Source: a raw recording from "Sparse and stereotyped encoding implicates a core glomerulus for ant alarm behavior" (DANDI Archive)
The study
The authors image the antennal lobe, the brain's first smell centre, in living clonal raider ants (Ooceraea biroi) while giving alarm pheromones, general odorants or paraffin oil (negative control). They ask how alarm pheromones are represented across glomeruli, and how alike this is between individuals.

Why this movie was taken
It is one of many recordings, from the unilateral alarm pheromone set; it was not chosen for what it shows and may be uneventful. The ant is a worker, 97-104 days into adulthood (ObirOrco-QF2, 15xQUAS-GCaMP6s, ie1-DsRed). GCaMP6s in olfactory sensory neuron axons brightens as calcium rises. 4-methyl-3-heptanol (48%) is given from 2.3 to 7.3 s. Right antennal lobe; up is lateral, right is anterior, though the picture may be rotated or mirrored. Left: fluorescence, dim planes brightened. Right: largest dF/F among planes against the first two volumes, black (0% or less) to white (+150%); falls are not shown, and movement or depth drift can cause speckle, patches or bright edges. Two-photon maximum projection of 8 of 33 planes (35-140 µm deep), so depth is lost. Sideways movement was corrected per plane; bleaching was not. 40 volumes, about 1.2 s apart, 0-47.18 s; 0.385 µm per pixel.

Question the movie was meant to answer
Does fluorescence change in the antennal lobe around the odour, and if so where, when and for how long?

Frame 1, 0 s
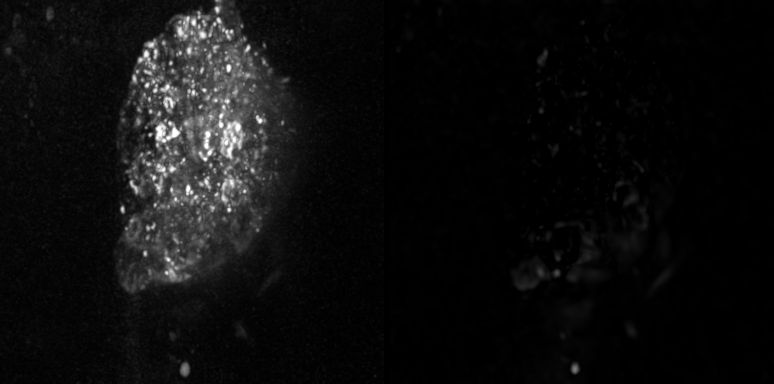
The ant's right antennal lobe is at rest, with no odour yet delivered. Its GCaMP6s-filled tissue consists of the axon endings of olfactory sensory neurons, whose cell bodies sit in the antenna. In insects generally, neurons sharing a receptor converge on one glomerulus, where they synapse onto projection neurons and local interneurons; clonal raider ants have roughly 500 glomeruli. Odour binding to receptors containing Orco depolarises the neurons, spikes reach the terminals, and calcium enters and brightens GCaMP6s. The 4-methyl-3-heptanol pulse, from 2.3 s, therefore tests which glomeruli receive alarm pheromone input, and for how long.

Resting fluorescence outlines a compact, oval lobe. Dense bright specks and a few strong clusters fill most of it, while the end that is medial in the stated orientation is smoother and dimmer, with rounded glomerulus-like contours. The specks may be axon varicosities or indicator aggregates, so brightness alone does not show activity.

The dF/F map is nearly dark. Faint rings and patches toward the medial end mean only that this volume is slightly brighter than the average of the two baseline volumes, of which it is one. A small body well outside the lobe shows the same, so slight drift or bleaching is likelier than a response, though spontaneous activity remains possible.

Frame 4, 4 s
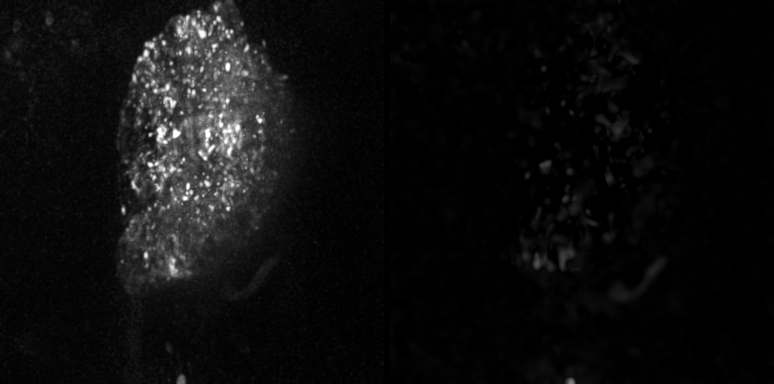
The sensory axon terminals show no clear response yet, although the current volume falls about 1.3 s into the nominal pulse. No glomerulus stands out as a uniformly brightened, rounded unit. Weak, irregular dF/F patches appear near the medial end in the volume closest to odour onset, and some persist now, but their shapes change between volumes and similar speckle is scattered through the lobe.

Brain movement probably explains much of this. A curved strand outside the lobe, perhaps a trachea or neurite, is clear before the odour, fades, then returns, while the small body beyond the medial end also shifts. The rounded glomerulus-like contours seen medially at rest have become less distinct, as expected if tissue moves through the imaged depths. This favours movement over bleaching as the source of the earlier patches.

A small early medial calcium rise remains possible. Vapour may also still be reaching the antenna, so a delayed response is not excluded.

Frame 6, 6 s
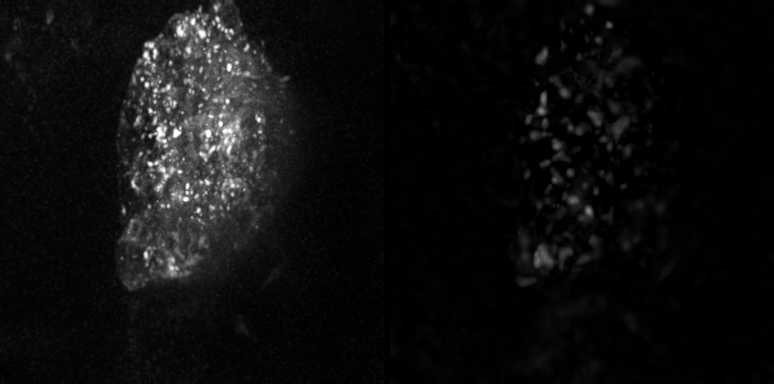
No glomerulus yet shows a convincing odour response in its sensory terminals, about 3.7 s into the nominal pulse, and brain movement explains most of what has changed. A small posterior-medial patch, weak at 4 s, is broader and more rounded by 6 s, as calcium building up in one glomerulus might look. A diffuse mid-medial area has also been faintly raised since 5 s. A patch in the anterior half of the lobe, toward its lateral side, persists without clear growth.

Other signals behave like displaced tissue. At 5 s a rounded spot on the anterior-medial margin and an arc along the medial rim brighten, then both are gone by 6 s, as the outside strand fades and the medial glomerulus-like contours return. GCaMP6s usually decays more slowly than that during continuing odour. The fine speckle, which more than doubles in extent between 5 and 6 s, probably reflects bright puncta shifting in depth, not broad activation, and the same shift could produce the posterior-medial patch. Vapour may still be on its way to the antenna: in this ant's other recording of the same odour, no large glomerular response has begun by this time.

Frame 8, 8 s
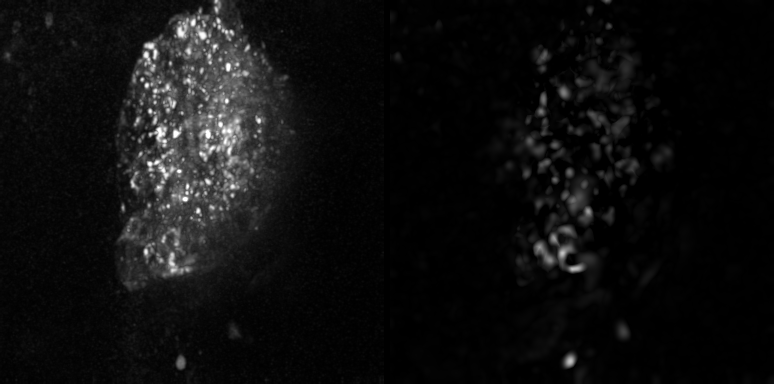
One glomerulus's sensory terminals probably begin to respond now, about 6 s after the nominal odour onset and 1 s after its nominal end. In the anterior middle of the lobe, at a place that stayed at baseline in every earlier volume, dF/F rises to about 18%. A rounded, bright-rimmed contour appears there in the fluorescence while neighbouring puncta keep their places. That fits calcium entering one glomerulus's terminals, perhaps densest at the rim, which sensory axons penetrate in hornets (PMC5469875). The lateness is not a problem: in this ant's other recording of the same odour, the glomerulus at the matching place also first brightens at 8.5 s, probably because vapour takes seconds to arrive. A weaker patch near the anterior margin rises at the same time.

A smooth mid-medial area, faint since 5 s, steps up at 7 s and persists. Speckle spreads through the lobe over the same volumes and the mid-medial fluorescence itself does not rise, so displaced tissue is likelier there than odour-evoked calcium.

The posterior-medial patch breaks into arcs by 7 s, and beside it two open rings form by 8 s. A bright body has just appeared outside the lobe, so these are probably glomerular edges changing depth.

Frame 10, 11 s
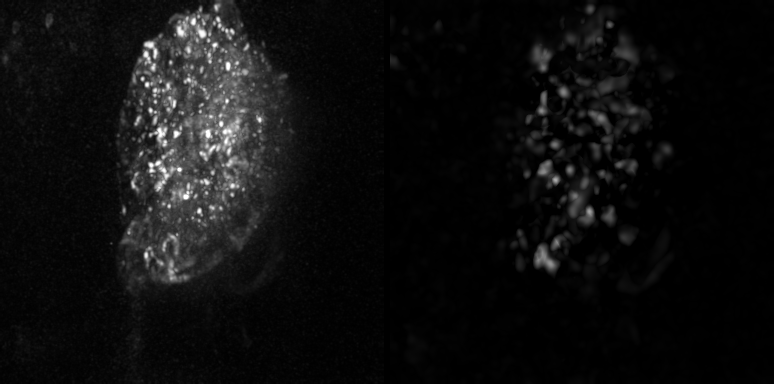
The responding anterior-middle glomerulus strengthens, then partly drops out of view as the brain shifts, about 2-4 s after the nominal pulse end. Its dF/F climbs from about 18% at 8 s to 41% at 10 s over an area some 9 µm across, as calcium accumulating in one glomerulus's sensory terminals would do. At 11 s it halves and shrinks, just as the anterior-medial margin of the lobe sharpens, a curved strand appears beyond it and the outside bodies vanish. So sudden a fall is probably depth displacement of a still-active glomerulus, not calcium clearance. The weaker patch near the anterior margin persists through both volumes.

The two rings beside the posterior-medial patch hold through 10 s, then largely disappear in the same shift, and the posterior-medial patch becomes more compact, so these are mainly displaced tissue. A diffuse patch at the medial end likewise goes.

The mid-medial area stays raised, though narrower and more uneven at 11 s, with no further growth. Slow calcium decay or a lasting depth offset could each keep it so. The lobe as a whole shows no broad activation.

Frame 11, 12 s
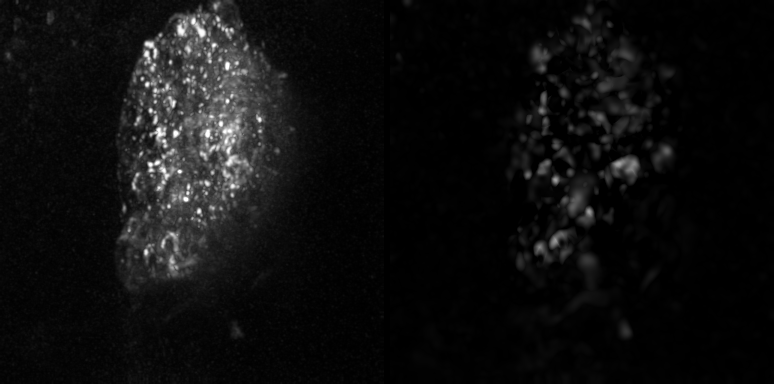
The anterior-middle glomerulus is again broad and bright about 5 s after the nominal pulse end, so its sensory terminals are probably still holding raised calcium. Its dF/F reaches about 52% over an area some 10 µm across, above the 10 s peak, and its bright rim is obvious in the fluorescence, while the surrounding tissue is no brighter than before. The weaker patch near the anterior margin also reaches its strongest level so far. In other ants given this odour, responses likewise grow for several seconds after the nominal pulse, so the timing fits lingering odour or continued receptor firing.

Brain position still modulates what is seen. An outside body is visible again, the curved strand and sharp anterior-medial margin have faded, and the posterior-medial rings partly return, so the tissue has probably moved back toward its 10 s depth. That explains the dip at 11 s.

The mid-medial area becomes broader and smoother again with this shift, so its narrowing at 11 s was probably displacement rather than decay.

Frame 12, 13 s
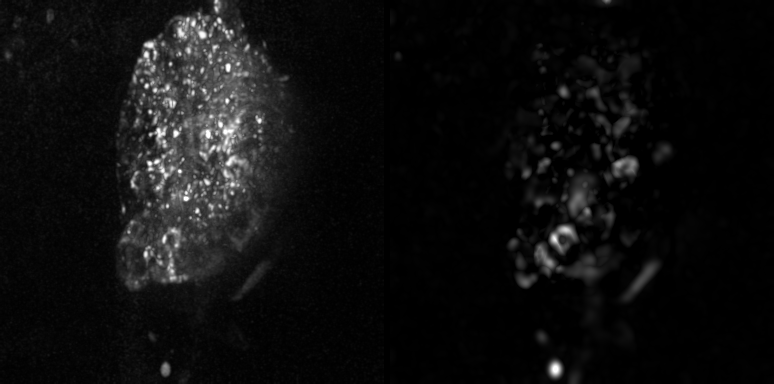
The anterior-middle glomerulus stays active through another depth shift, about 6 s after the nominal pulse end. A strand beyond the anterior-medial margin reappears, that margin sharpens, and a bright oval body appears outside the lobe while the one seen at 12 s vanishes. The glomerulus nevertheless keeps its place and strength, near 49% dF/F, now with a darker centre inside its bright rim. Persistence across this change favours calcium held in its sensory terminals over tissue passing through the imaged depths. The weaker patch near the anterior margin persists too, but dims.

The mid-medial area also stays broad and smooth. Its persistence could mean raised calcium or a depth offset that has lasted since about 7 s.

The strongest change, a posterior-medial arc closing into a bright ring, could be calcium entering axons at a glomerular rim. Because rounded contours sharpen nearby and the medial rim brightens too, displaced tissue is likelier.

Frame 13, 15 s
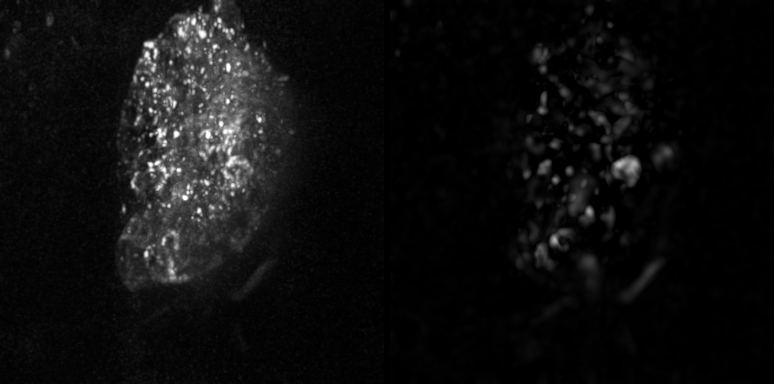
The anterior-middle glomerulus strengthens further about 7 s after the nominal pulse end: its dF/F reaches about 66% over an area some 11 µm across, and its darker centre partly fills. Its rim also brightens in the fluorescence, while puncta just medial to it stay in place, so calcium is probably still high in its sensory terminals. Lingering odour or continued receptor firing could sustain it, since a response still growing at this time is also seen in this ant's other recording and in other ants. A small change in depth may add to the gain within one volume.

The mid-medial area keeps its position but dims without the marked narrowing seen at 11 s, though one volume cannot establish calcium clearance.

The posterior-medial ring weakens and opens back into an arc within one volume, while the outside oval body vanishes and the medial rim dims. This supports displacement for the ring; the strand beyond the lobe persists, so the tissue has not simply returned to an earlier position.

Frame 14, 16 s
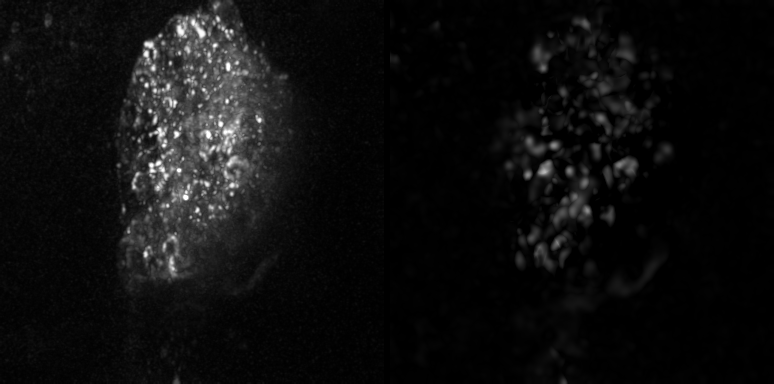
The ant's brain makes one of its larger depth shifts so far, more than 8 s after the nominal pulse end, and this temporarily weakens the view of the responding glomerulus. The rounded medial contours and anterior-medial margin of the lobe fade, the outside strand blurs, and a bright body appears far beyond the medial end, so different tissue now fills the imaged depths.

The anterior-middle glomerulus falls to about 37% dF/F and loses its medial part within one volume, as its contour weakens in the fluorescence. So abrupt a drop alongside the anatomy is probably movement rather than calcium clearing. Yet it stays far above the baseline it held before 8 s, so its sensory terminals are probably still active.

The mid-medial area persists, slightly brighter in its medial part, so its dimming at 15 s has not continued. New elongated patches beside it, extending posterior-medially, appear together with stronger speckle through much of the lobe. They are probably displaced puncta and glomerular edges rather than spreading activation.

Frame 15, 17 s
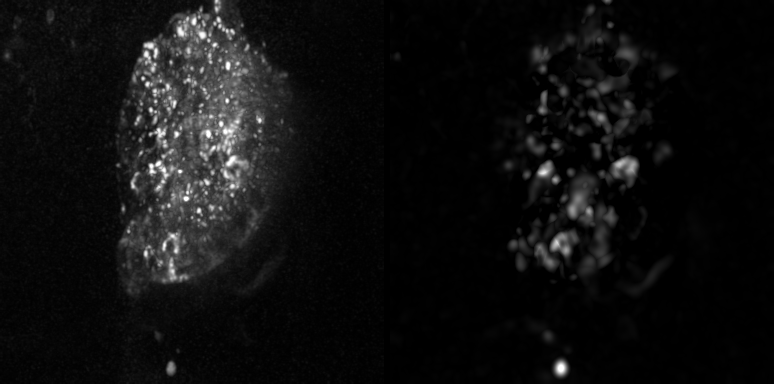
The anterior-middle glomerulus returns to full view as the brain moves back toward an earlier depth, about 10 s after the nominal pulse end. The anterior-medial margin and rounded medial contours of the lobe sharpen again, a bright oval body becomes distinct beyond the medial end, and the glomerulus refills to about 68% dF/F, slightly above its 15 s level. Its loss at 16 s was therefore mainly displacement, while its continued strength shows that calcium in the sensory terminals has probably not begun to clear.

The posterior-medial arc brightens with the same shift and speckle through the lobe is at its strongest so far, so these changes are probably displaced tissue. The mid-medial area becomes a broad, smooth unit again, while the elongated patches that joined it at 16 s break up. Its persistence leaves lingering calcium possible, but equally fits a lasting depth offset. Weak, diffuse patches also reappear near the medial end, as they have done at several brain positions since 8 s; whether they are deeper responding tissue or only displaced tissue cannot be told.

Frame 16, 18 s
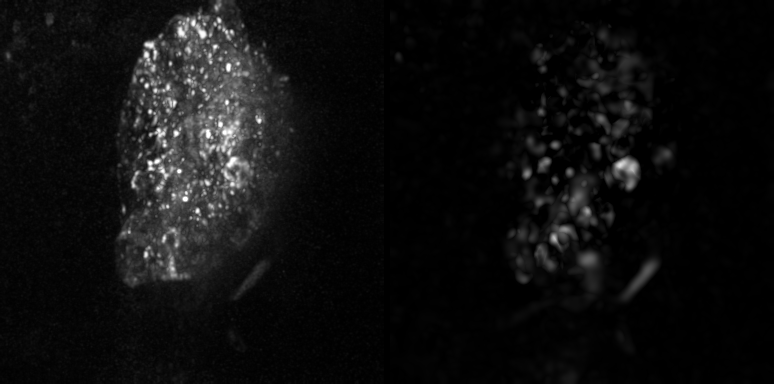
The anterior-middle glomerulus reaches its strongest response about 11 s after the nominal pulse end, near 79% dF/F over an area some 12 µm across. Its own fluorescence is now about 70% brighter than at 7 s, while the tissue around it is unchanged, so calcium concentrated in one glomerulus's sensory terminals is more likely than a general change in depth. A peak this long after the pulse also fits this ant's other recording of the odour, where the matching glomerulus is near its peak at the same time. Lingering odour, prolonged receptor firing and slow GCaMP6s decay could all contribute.

The brain has shifted again: the strand outside the lobe becomes sharp and bright, the oval body beyond the medial end vanishes, and the anterior-medial margin and rounded medial contours soften. Some of this volume's gain may come from that.

The mid-medial area dims and loses its brighter medial part, yet remains elevated. The posterior-medial arc thins into crescents around a dim centre, and a diffuse patch at the medial end brightens, probably glomerular edges and deeper tissue changing depth.

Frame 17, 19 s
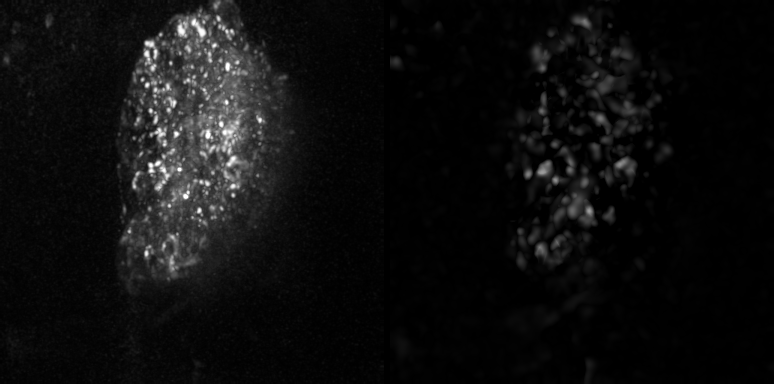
The ant's brain shifts depth again about 12 s after the nominal pulse end, apparently returning close to its 16 s position. The outside strand vanishes, the lobe's medial rim and rounded contours blur, and a faint body appears far beyond the medial end.

The anterior-middle glomerulus drops to about 35% dF/F and again loses its medial part, as at 16 s. A repeated fall at this position shows how strongly depth sets its apparent size. Its level is nevertheless almost the same as at 16 s, so its sensory terminals have probably cleared little calcium over those 3-4 s. The diffuse medial-end patch nearly disappears and the posterior-medial crescents dim and break up, which fits displaced tissue.

The mid-medial area stays elevated, its medial part brighter again as at 16 s, so the dimming at 18 s was not the start of steady calcium clearance. Lingering calcium there remains possible, but so does a lasting depth offset. A brighter posterior-middle spot is probably shifted puncta.

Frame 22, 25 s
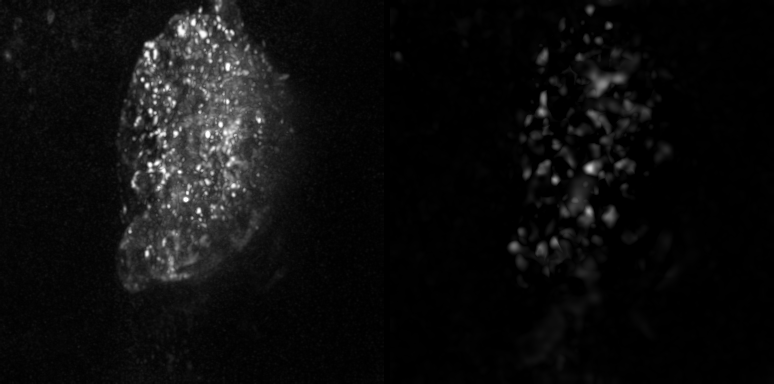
The anterior-middle glomerulus's response is waning by 18 s after the nominal pulse end. Its dF/F holds near 28% at 21-22 s and is about 20% by 25 s, although the lobe's medial rim is similarly sharp at 21 and 25 s, and the puncta just medial to it keep their places. That fits calcium slowly clearing from its sensory terminals, although the sharper fall since 18 s probably includes displacement. The weaker patch near the anterior margin holds a low, steady level.

The mid-medial candidate is broad and smooth at 21 s and again at 25 s, and narrower between, when the rim blurs. It dims across those two positions, but bleaching or imperfect depth matching could explain that.

A patch in the anterior-lateral lobe, weak and diffuse at 19 s, strengthens by 23 s, and a compact spot just lateral to the mid-medial area appears abruptly at 23 s. Both persist to 25 s although the rim resharpens, so local calcium entry, perhaps spontaneous, is possible. Starting so long after the pulse, they are unlikely to be direct odour responses. The strand outside the lobe reappears sharply at 21 s, then fades, confirming continued movement.

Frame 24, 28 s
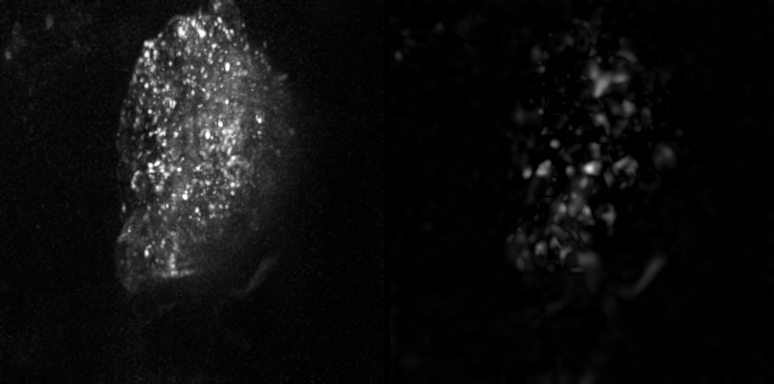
The ant's brain moves through two further depth positions by about 21 s after the nominal pulse end, while the odour response in the anterior-middle glomerulus keeps fading beneath that movement. At 27 s the lobe's medial rim blurs and a faint body appears far beyond the medial end; by 28 s that body is gone and the outside strand is sharp. At 18 s, when the strand was similarly sharp, the glomerulus stood near 79% dF/F; now it reaches only about 27%. A loss of two thirds across similar positions fits calcium clearing from its sensory terminals.

The mid-medial candidate rebrightens medially at 27 s, as at 16 and 19 s, then dims and breaks up at 28 s, much as it dimmed with the sharp strand at 18 s. Brain position explains much of its fluctuation. A posterior-middle partial ring that appears for one volume is probably displaced tissue too.

The anterior-lateral patch and the compact spot lateral to the mid-medial area persist through both shifts. Spontaneous calcium in sensory terminals could sustain them, but so could slow depth drift or stable puncta offset from baseline; their late onset still argues against a direct odour response.

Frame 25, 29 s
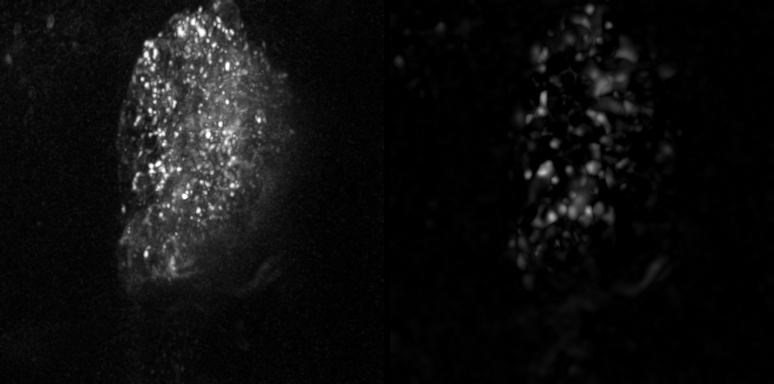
The anterior-middle glomerulus's response is nearly over about 22 s after the nominal pulse end. It shrinks to a small streak near 10% dF/F as its rim dims in the fluorescence, while the puncta just medial to it remain in place. Calcium has probably largely cleared from its sensory terminals, although this volume's step down includes another depth shift: the strand outside the lobe softens and dims, the diffuse medial-end patch vanishes, and the posterior-medial patches shrink to faint fragments.

The mid-medial candidate, broken up at 28 s, becomes a smoother diffuse unit again, with a row of bright puncta along its medial edge. Recovery within one volume, this late, supports displacement over calcium clearing and re-entering its terminals.

The anterior-lateral patch keeps its place but is dimmer and more diffuse, while the compact spot lateral to the mid-medial area also dims. Both survive another shift, so spontaneous calcium remains possible, but their dimming alongside the movement gives no clear sign of calcium clearance.

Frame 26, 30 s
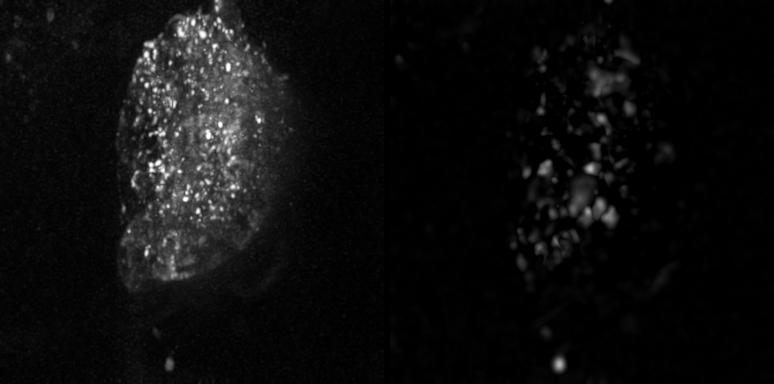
The ant's brain shifts depth again about 23 s after the nominal pulse end, and the changes follow anatomy rather than the odour. The lobe's medial rim sharpens, its rounded contours return and a bright oval body appears beyond the medial end, while the outside strand fades.

The mid-medial candidate becomes a smooth, well-bounded oval the size of a glomerulus, as it did at 21 and 25 s when the rim was also sharp. This is probably one glomerulus coming more fully into the imaged depths. Its sensory terminals could still hold extra calcium, but a lasting depth offset would look the same. Along its medial edge, the posterior puncta dim as the anterior ones enlarge, which also suggests displacement.

The compact spot lateral to it brightens again, so its dimming at 29 s was not lasting calcium clearance. The anterior-lateral patch keeps its place and outline, while an elongated band just medial to it disappears, probably displaced tissue. The patch's persistence leaves spontaneous calcium possible there.

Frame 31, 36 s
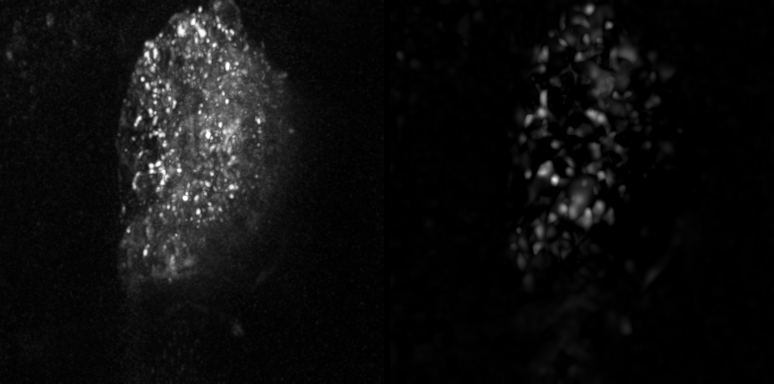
The anterior-middle glomerulus returns to its pre-odour level about 25 s after the nominal pulse end. Its last streak fades from about 11% dF/F at 31 s to 2% at 33 s, and it stays within a few per cent of baseline to 36 s although the brain keeps moving. Calcium has probably cleared from its sensory terminals. The weaker patch near the anterior margin also declines, but remains faintly visible.

The mid-medial candidate, by contrast, remains elevated without steady decay. It keeps its place and most of its oval shape while the outside oval body disappears, returns at 34 s and vanishes again, the strand brightens at 33 s, and the medial rim blurs by 36 s. So its outline does not depend on a sharp rim, as I suggested at 30 s. A plateau outlasting the other glomerulus's whole response fits a lasting depth offset better than lingering calcium.

A partial ring near the medial end brightens at 31 s and breaks up by 34 s, probably a glomerular edge changing depth. The compact spot lateral to the candidate dims while a posterior-middle punctum strengthens unevenly to 36 s. Stronger speckle through much of the lobe makes displaced puncta the likelier cause.

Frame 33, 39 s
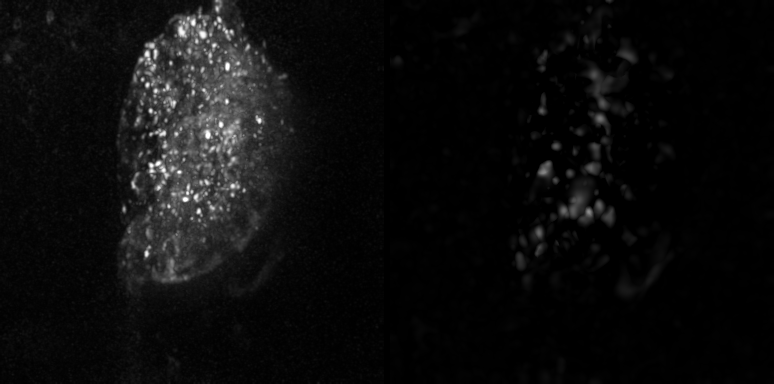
The ant's brain shifts toward a position that resembles rest more closely, about 32 s after the nominal pulse end, and dF/F falls across most of the lobe. Speckle weakens by 38 s and again by 39 s, as the body beyond the medial end vanishes, the outside strand returns and then the medial rim and rounded contours sharpen. This drop is too fast for bleaching alone and too scattered for calcium clearing from a few glomeruli, so much of the stronger speckle at 36 s was probably depth mismatch. The posterior-middle punctum I noted as strengthening also shrinks, while the larger patch beside it persists.

The mid-medial candidate dims modestly but keeps its oval form and the puncta along its medial edge. Lingering calcium in its sensory terminals remains possible, as does residual depth offset. The anterior-lateral patch becomes dimmer and more branched, unlike one uniformly active glomerulus. No new odour-locked response appears.

